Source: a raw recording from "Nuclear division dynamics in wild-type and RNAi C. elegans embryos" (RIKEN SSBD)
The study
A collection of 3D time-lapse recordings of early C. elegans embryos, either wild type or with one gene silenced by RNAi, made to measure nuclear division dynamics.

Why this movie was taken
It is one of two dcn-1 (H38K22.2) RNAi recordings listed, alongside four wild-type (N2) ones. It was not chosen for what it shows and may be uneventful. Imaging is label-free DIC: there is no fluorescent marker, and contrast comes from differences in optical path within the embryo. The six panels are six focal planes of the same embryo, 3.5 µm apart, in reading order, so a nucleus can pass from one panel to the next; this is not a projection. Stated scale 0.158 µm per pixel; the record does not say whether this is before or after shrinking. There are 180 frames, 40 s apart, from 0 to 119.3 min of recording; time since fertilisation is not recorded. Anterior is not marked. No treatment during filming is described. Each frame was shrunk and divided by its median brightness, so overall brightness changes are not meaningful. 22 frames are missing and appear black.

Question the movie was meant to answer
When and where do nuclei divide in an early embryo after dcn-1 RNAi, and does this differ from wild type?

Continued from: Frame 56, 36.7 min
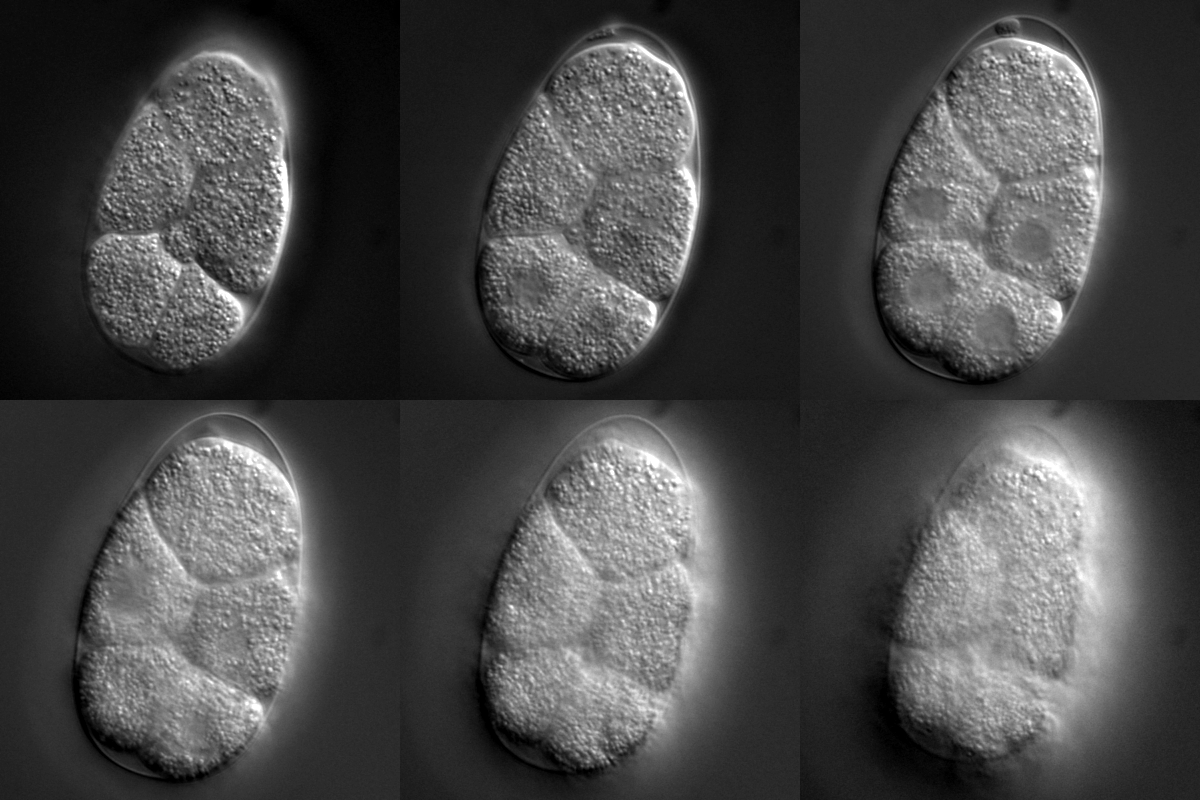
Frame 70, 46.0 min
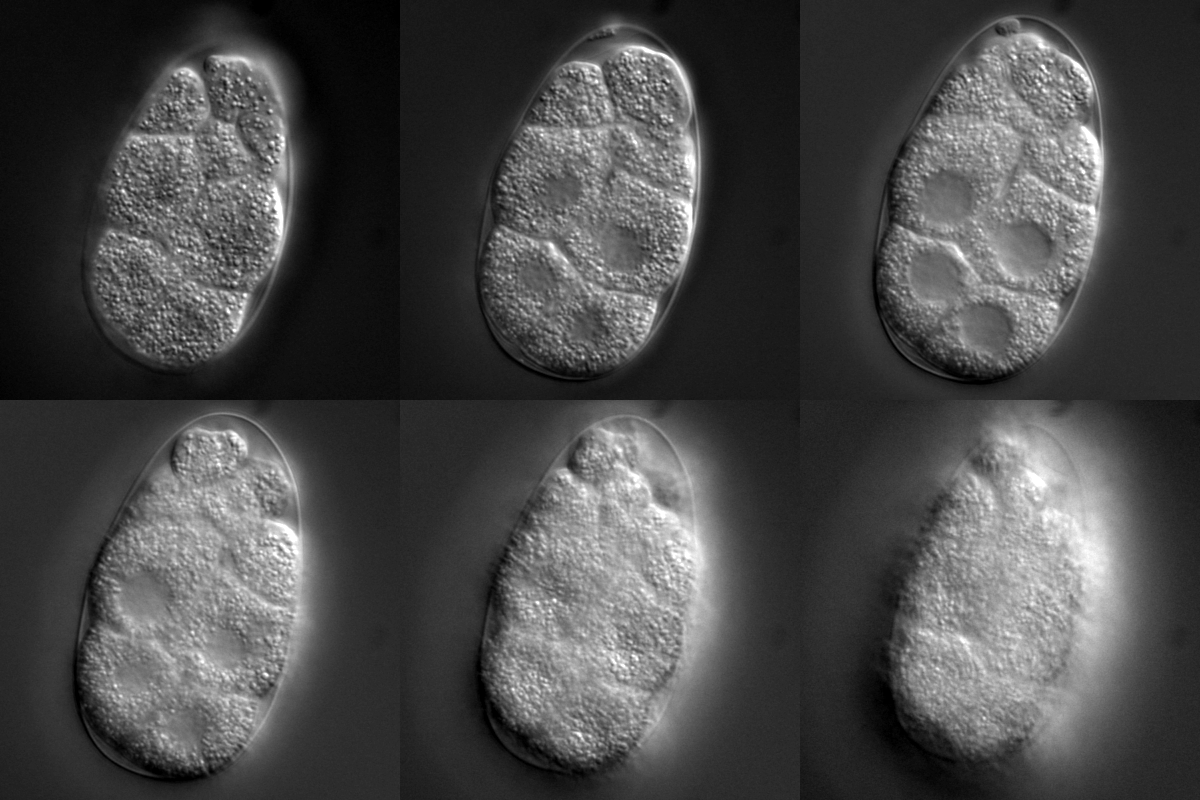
The posterior daughters now behave as one binucleate cell. The boundary between them fades from the shallow plane by 38.0 min and the polar notch smooths out. Their nuclei come nearly side by side by 40.0 min with no wall between them, which strongly favours furrow regression over tilt. Two separate chromosome sets therefore survive in shared cytoplasm. The anterior pair may be following: their partition weakens after about 42.7 min, leaving mainly a cleft at its anterior end. All four nuclei enlarge as intact discs, so none has entered the next mitosis.

The lobe, meanwhile, blebs from about 38 min, only three to four minutes after the nuclei re-formed, and is cut by deep clefts into several compact pieces by 42.7–46.0 min, none with a visible nucleus. This second bout of contraction therefore starts early in interphase, not just before mitosis as the first did, so a cytoplasmic clock alone explains it less well. Actomyosin tension without a spindle to place the furrows, or progressive cortical instability, is the likelier driver. The anterior cells round and expand into space the lobe gives up.

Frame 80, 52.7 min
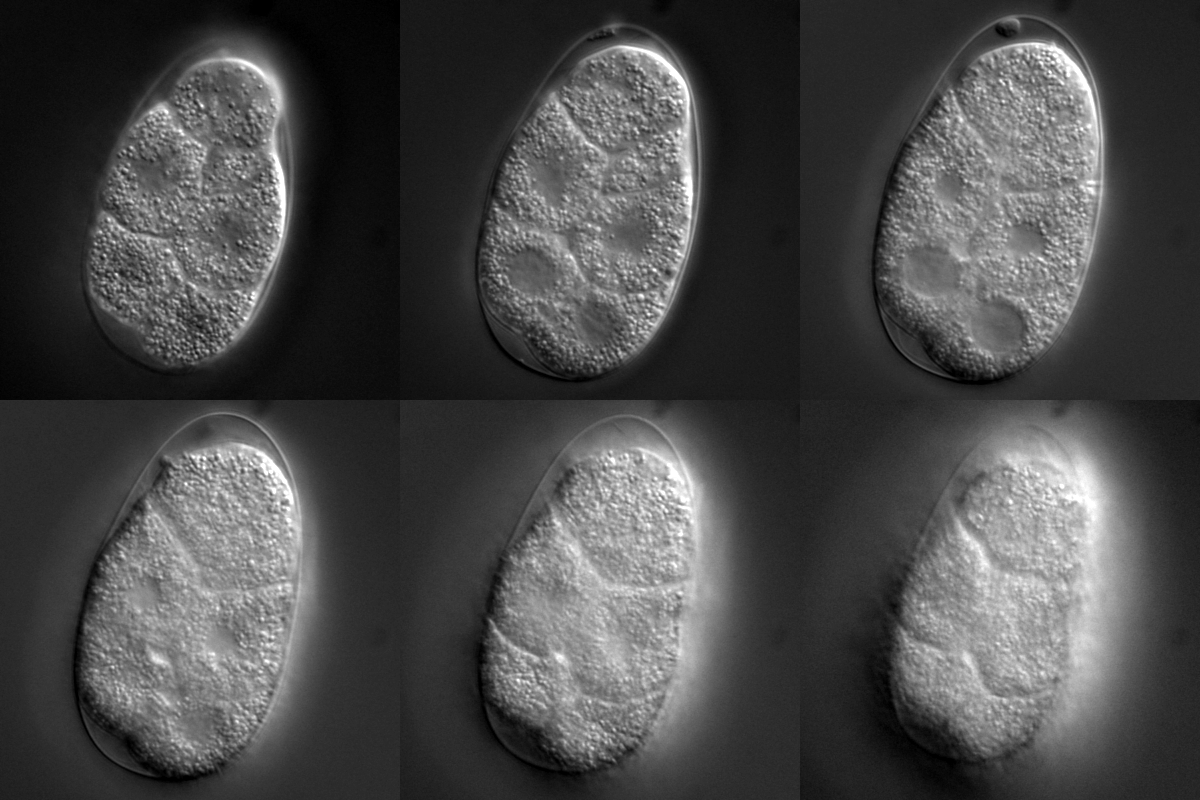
The two anterior nuclei enter mitosis ahead of the posterior pair. All four are large, sharp discs at 48 min. Between 50.7 and 52.7 min the anterior two lose their large outlines, leaving only small smooth discs in the third plane and diffuse granule-poor areas in shallower ones, consistent with nuclear envelope breakdown. The small discs may be spindles seen nearly end-on, with their axes running through depth. This comes about 21 minutes after the previous breakdown, against roughly 14–16 minutes for AB's daughters in three wild-type embryos, so the slow cycle continues.

The posterior nuclei remain crisp. Synchrony of the anterior pair fits shared cytoplasm: no wall is clear between them in deeper planes. The new front–back lag may mean the embryo retains some anterior–posterior polarity, since more posterior cells divide later in wild type; differences in cell size or nuclear-to-cytoplasmic ratio could also explain it.

The lobe's compact pieces largely coalesce into one smooth dome by about 50.7 min, so they were probably incompletely cleaved, not separate as I implied; a small wedge remains in shallow planes. Relaxation near mitotic entry repeats the previous cycle. Meanwhile, the posterior cell indents between its nuclei, probably through cortical contraction.

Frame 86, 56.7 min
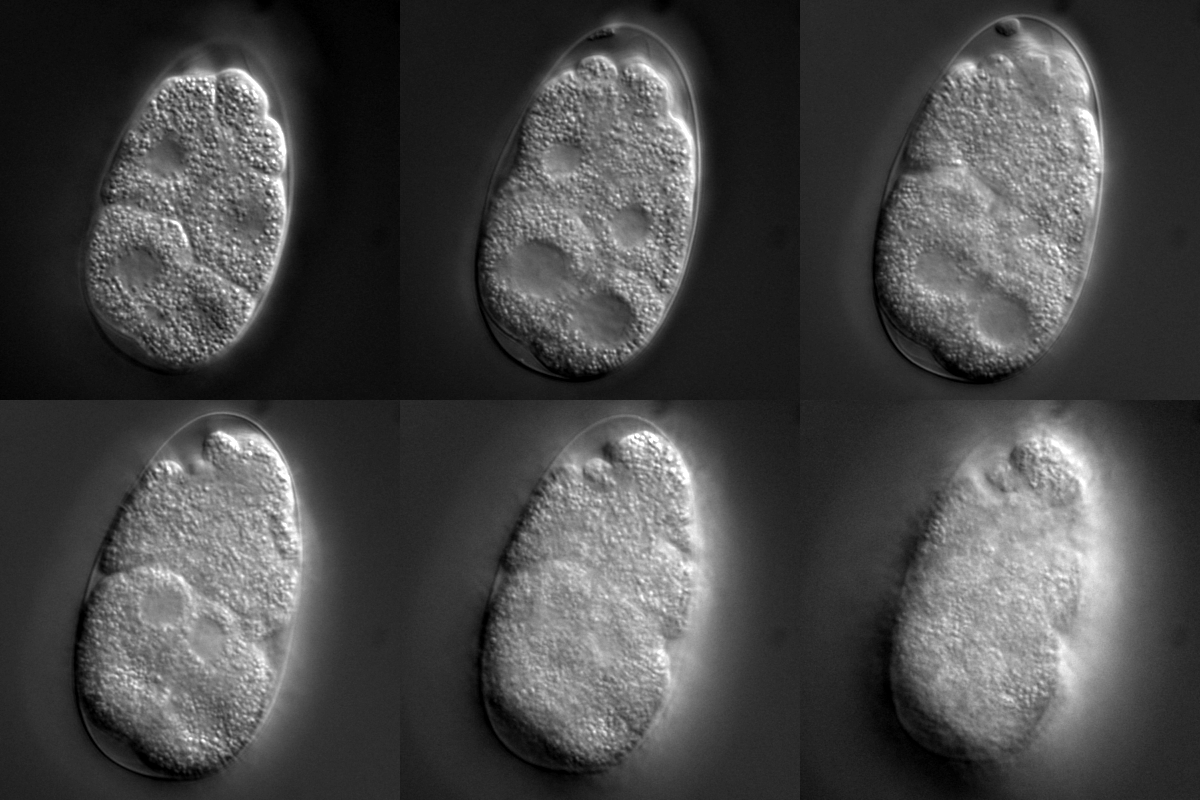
The anterior pair completes mitosis while the posterior nuclei remain in interphase, raising the count from four to six. Small smooth discs sharpen from about 54.7 min, and by 56.7 min two lie in the second plane and two in the fourth. The sister sets therefore separated mainly through depth, which supports the end-on spindle reading. The posterior nuclei stay large, although the left one is now oval and less crisp, possibly approaching mitosis.

The lobe may no longer be a separate compartment: its boundary fades from the second plane at 53.3–54.7 min, leaving the shallow anterior nuclei in apparently continuous cytoplasm with it. A curved boundary persists in the fourth plane, separating the deep nuclei from anterior cytoplasm; whether it is a new furrow or the displaced lobe boundary is unclear.

Blebs spread around the anterior rim as nuclei re-form. The previous bout also began soon after nuclei re-formed, so contraction released at mitotic exit, perhaps in shared cytoplasm, now explains the timing better than an independent lobe clock that peaks before mitosis.

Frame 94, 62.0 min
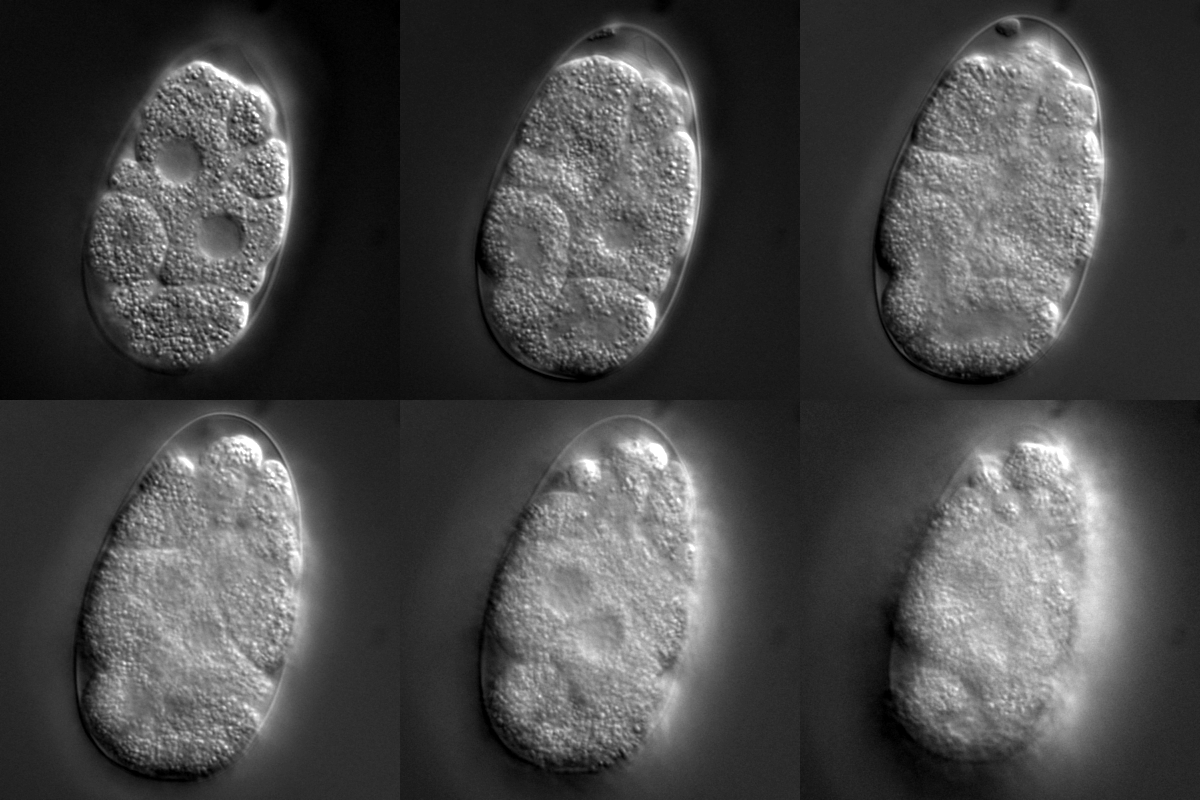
The posterior nuclei now enter mitosis, about nine minutes after the anterior pair. They are still recognisable discs at 60.0 min, but by 61.3–62.0 min they give way to elongated granule-poor zones, consistent with envelope breakdown and spindle assembly. The zones lie roughly perpendicular, the left near the long axis and the posterior one across it. The pair remains synchronous, while its lag behind the anterior nuclei now exceeds that seen in the previous division, consistent with retained polarity or size-dependent timing.

The posterior cell also cleaves between its nuclei from above: by 60.0 min curved walls outline two rounded bodies in shallow planes, and a side notch deepens by 62.0 min. My binucleate reading may now hold only deeper, where the granule-poor zones still appear to meet.

The anterior daughter nuclei enlarge and separate further in depth, reaching the first and fifth planes. No clear wall divides either pair, so two binucleate compartments are likely. Anterior blebbing persists through this interphase, further weakening a strict lobe clock.

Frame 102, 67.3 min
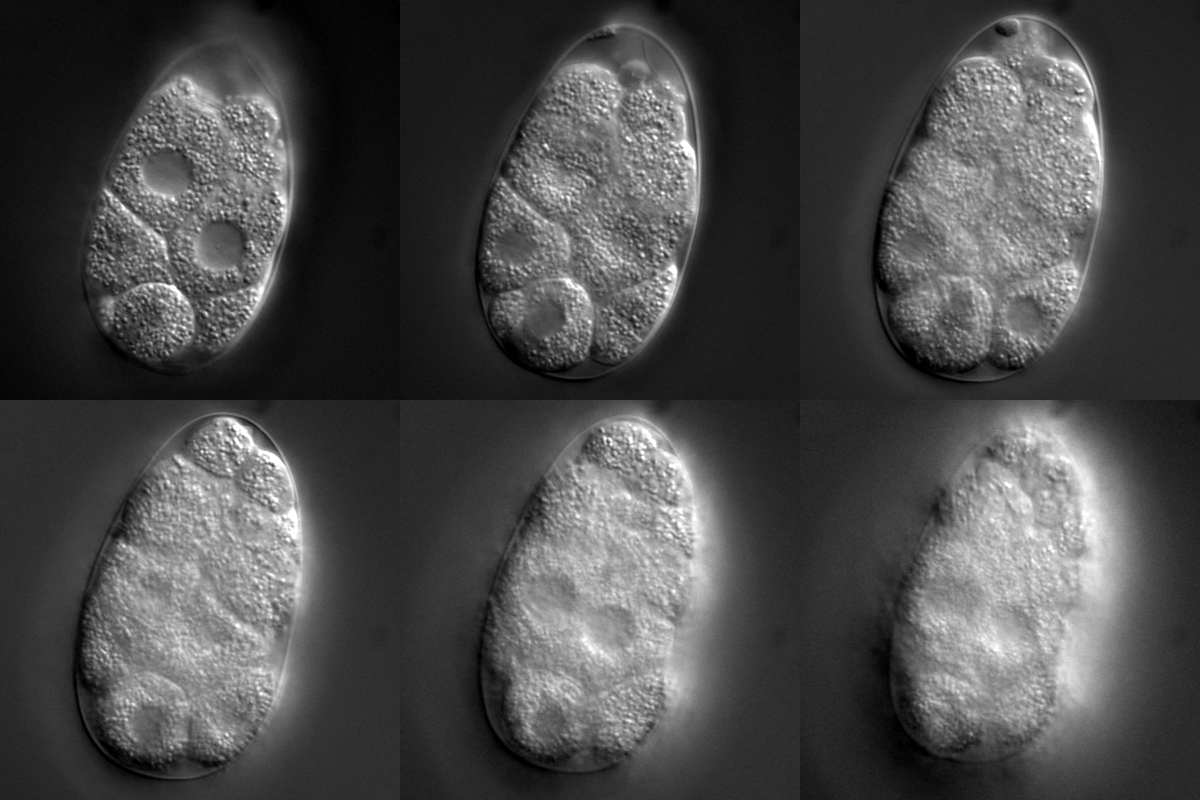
The posterior cell completes mitosis with effective cytokinesis, raising the nuclear count from six to probably eight. By 62.6 min a furrow splits the posterior body across the former transverse spindle. Nuclei re-form by about 65 min, one in each half. Sisters from the other spindle are probably the left-flank nucleus and a deeper one in the fourth and fifth planes, directly beneath the left posterior nucleus.

Walls now outline cells around most of these nuclei, so my binucleate compartment has largely been partitioned, although deep connections remain possible. The failed first furrow therefore did not prevent later spindles from specifying cleavage. The flank cell loses its rounded mitotic shape and flattens against its neighbours, consistent with falling cortical tension and renewed adhesion.

The four anterior nuclei remain large, intact interphase discs, two shallow and two deep, with no clear wall within either pair. Cortical contraction persists there: flank lobules merge back into the cell while compact lobes become sharply outlined at the anterior tip, again without a visible nucleus.

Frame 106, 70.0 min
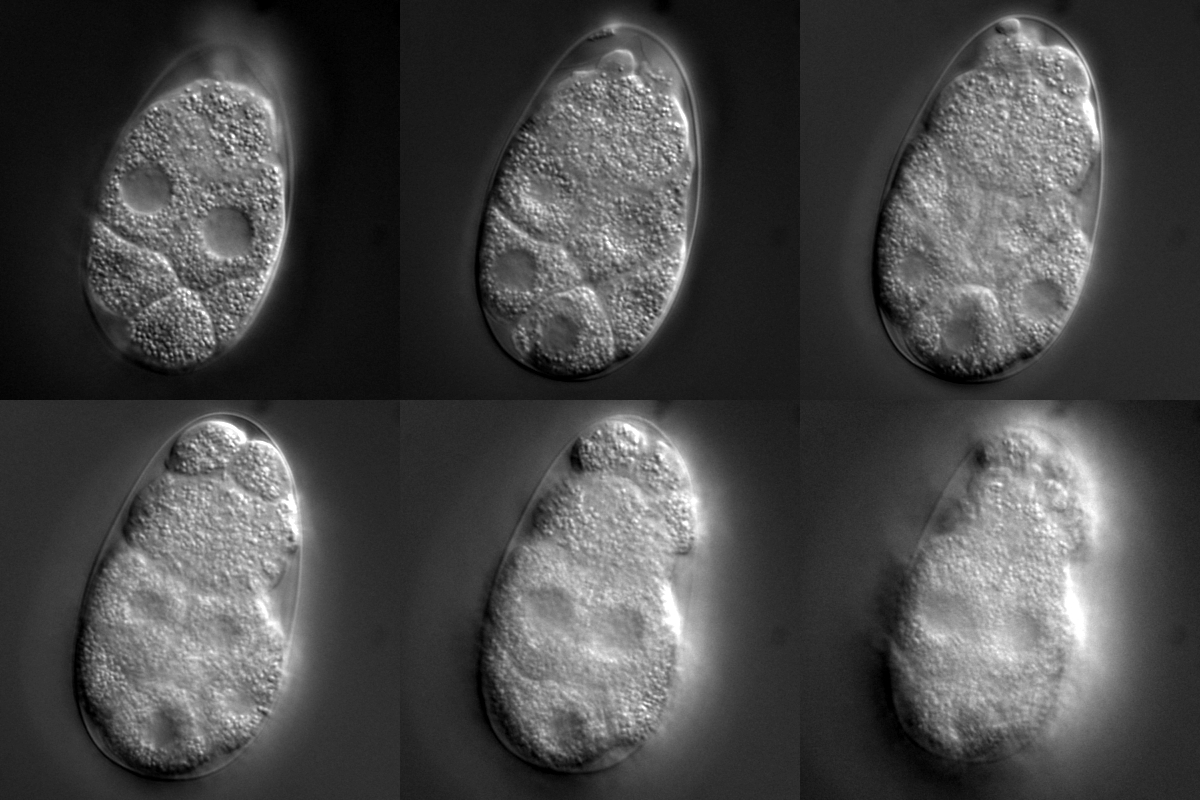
All eight nuclei stay in interphase as the embryo reshapes around them, so no division falls in this interval. The posterior cell that was round after mitosis becomes a wedge fitted between its neighbours, and the notch beside it largely closes in the third plane by 70.0 min. This continues the post-mitotic loss of cortical tension and spread of adhesion.

The anterior shallow lobules merge from about 68.6 min into one smooth dome. This resembles the relaxation before the last anterior mitosis, and these nuclei are now about 15 minutes past reformation, so their next entry may be near. The two compact lobes at the tip do not relax and still show no nucleus, perhaps because they have become separate fragments.

Below, a transverse boundary and flank cleft sharpen between the deep nuclear pair and the anterior cytoplasm, making a displaced compartment boundary or late cytokinesis more likely than a transient bleb. Each anterior pair shifts toward a side-by-side arrangement, still without a clear wall between its nuclei.

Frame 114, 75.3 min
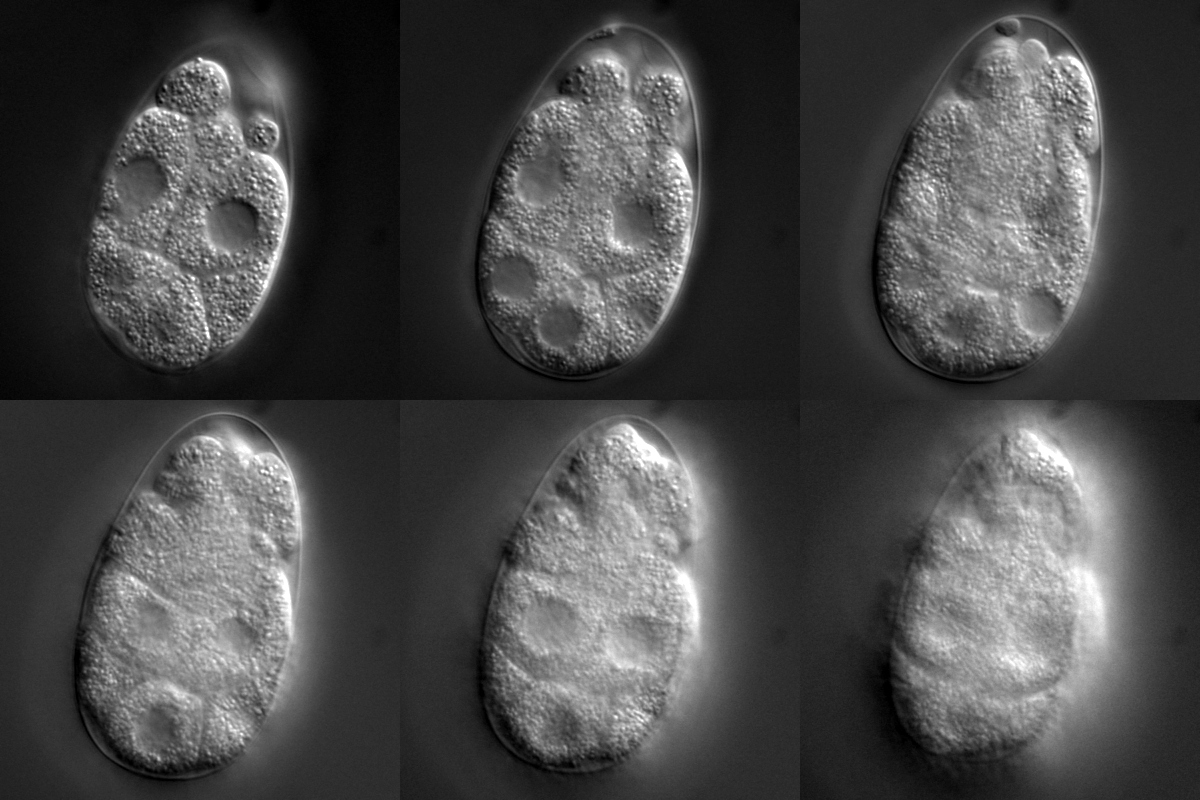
All eight nuclei remain intact, so the next anterior mitosis I thought was near has not begun about 20 minutes after those nuclei re-formed. Cortical contraction returns instead. The smooth shallow dome narrows from about 72 min, and by 75.3 min clefts carve it into rounded lobes at the tip, along the flank and around the two shallow nuclei. With no spindle visible, actomyosin contractility during interphase is the likely driver. Relaxation of the dome was therefore a poor predictor of mitotic entry.

The tip lobes also lose their sharp outlines in the fourth plane by 74.6–75.3 min, weakening my suggestion that they were separate fragments.

In the posterior, the wall between the left cell and the wedge-shaped cell fades from the first plane by 72.6 min, and no clear wall divides their nuclei in the second by 75.3 min. Because these nuclei once shared cytoplasm, the cells may be fusing again through furrow regression, although overlap could hide a tilted wall. Deeper, the boundaries around the anterior deep pair sharpen, supporting a distinct compartment.

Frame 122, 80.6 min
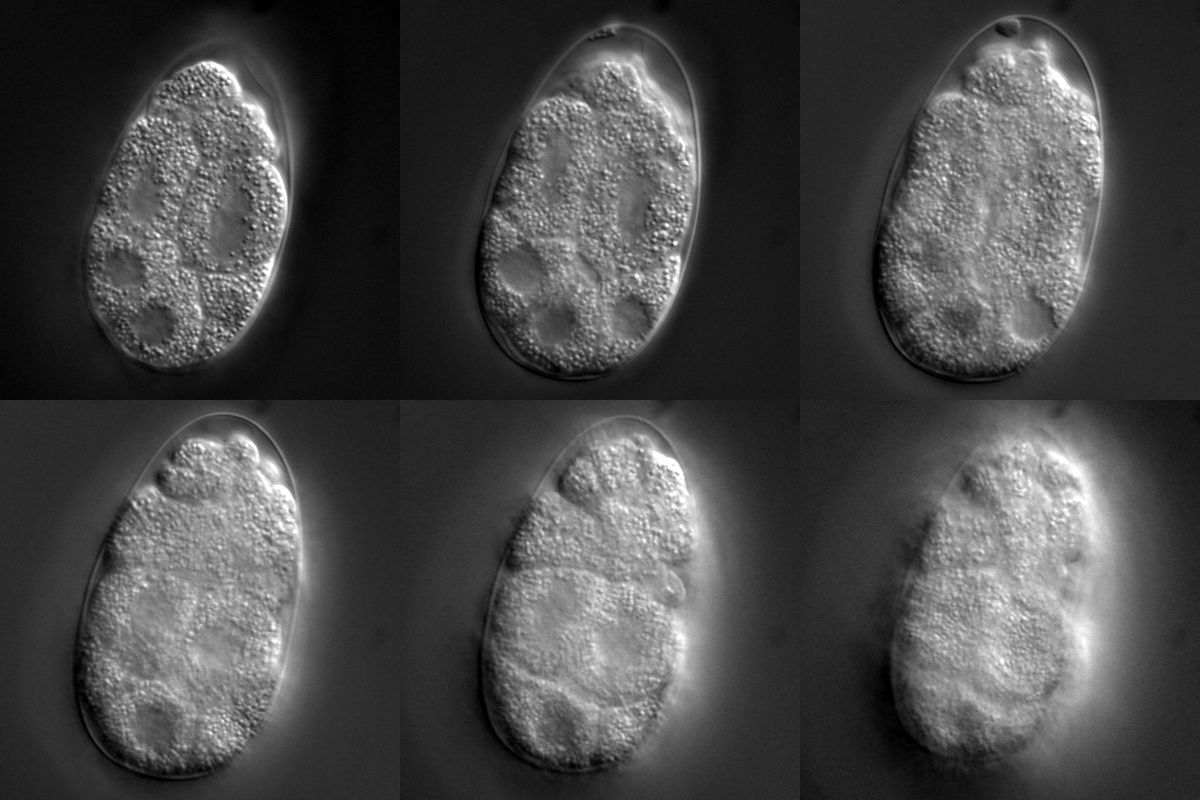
The two shallow anterior nuclei enter mitosis, about 25 minutes after they re-formed. Both are still discs at 78.6 min, blur and stretch by 80.0 min, and by 80.6 min give way to granule-poor zones lying nearly parallel to the embryo's long axis, consistent with envelope breakdown and spindle assembly. The deep pair also loses its crisp outlines in the fourth plane and is probably following, although a disc-like area remains in the fifth. All four posterior nuclei stay sharp, so anterior-first order holds for another cycle.

A boundary becomes clear between the two shallow mitotic domains from about 78 min, and the left one rounds up. They are therefore probably largely separate cells, weakening my shared-cytoplasm reading for this pair; nearly equal cell-cycle clocks could explain their synchrony. The deep pair still lies within one rounded compartment without a clear internal wall.

The flank lobes merge back before the nuclei dissolve, again pairing cortical relaxation with mitotic entry, while blebs persist at the tip.

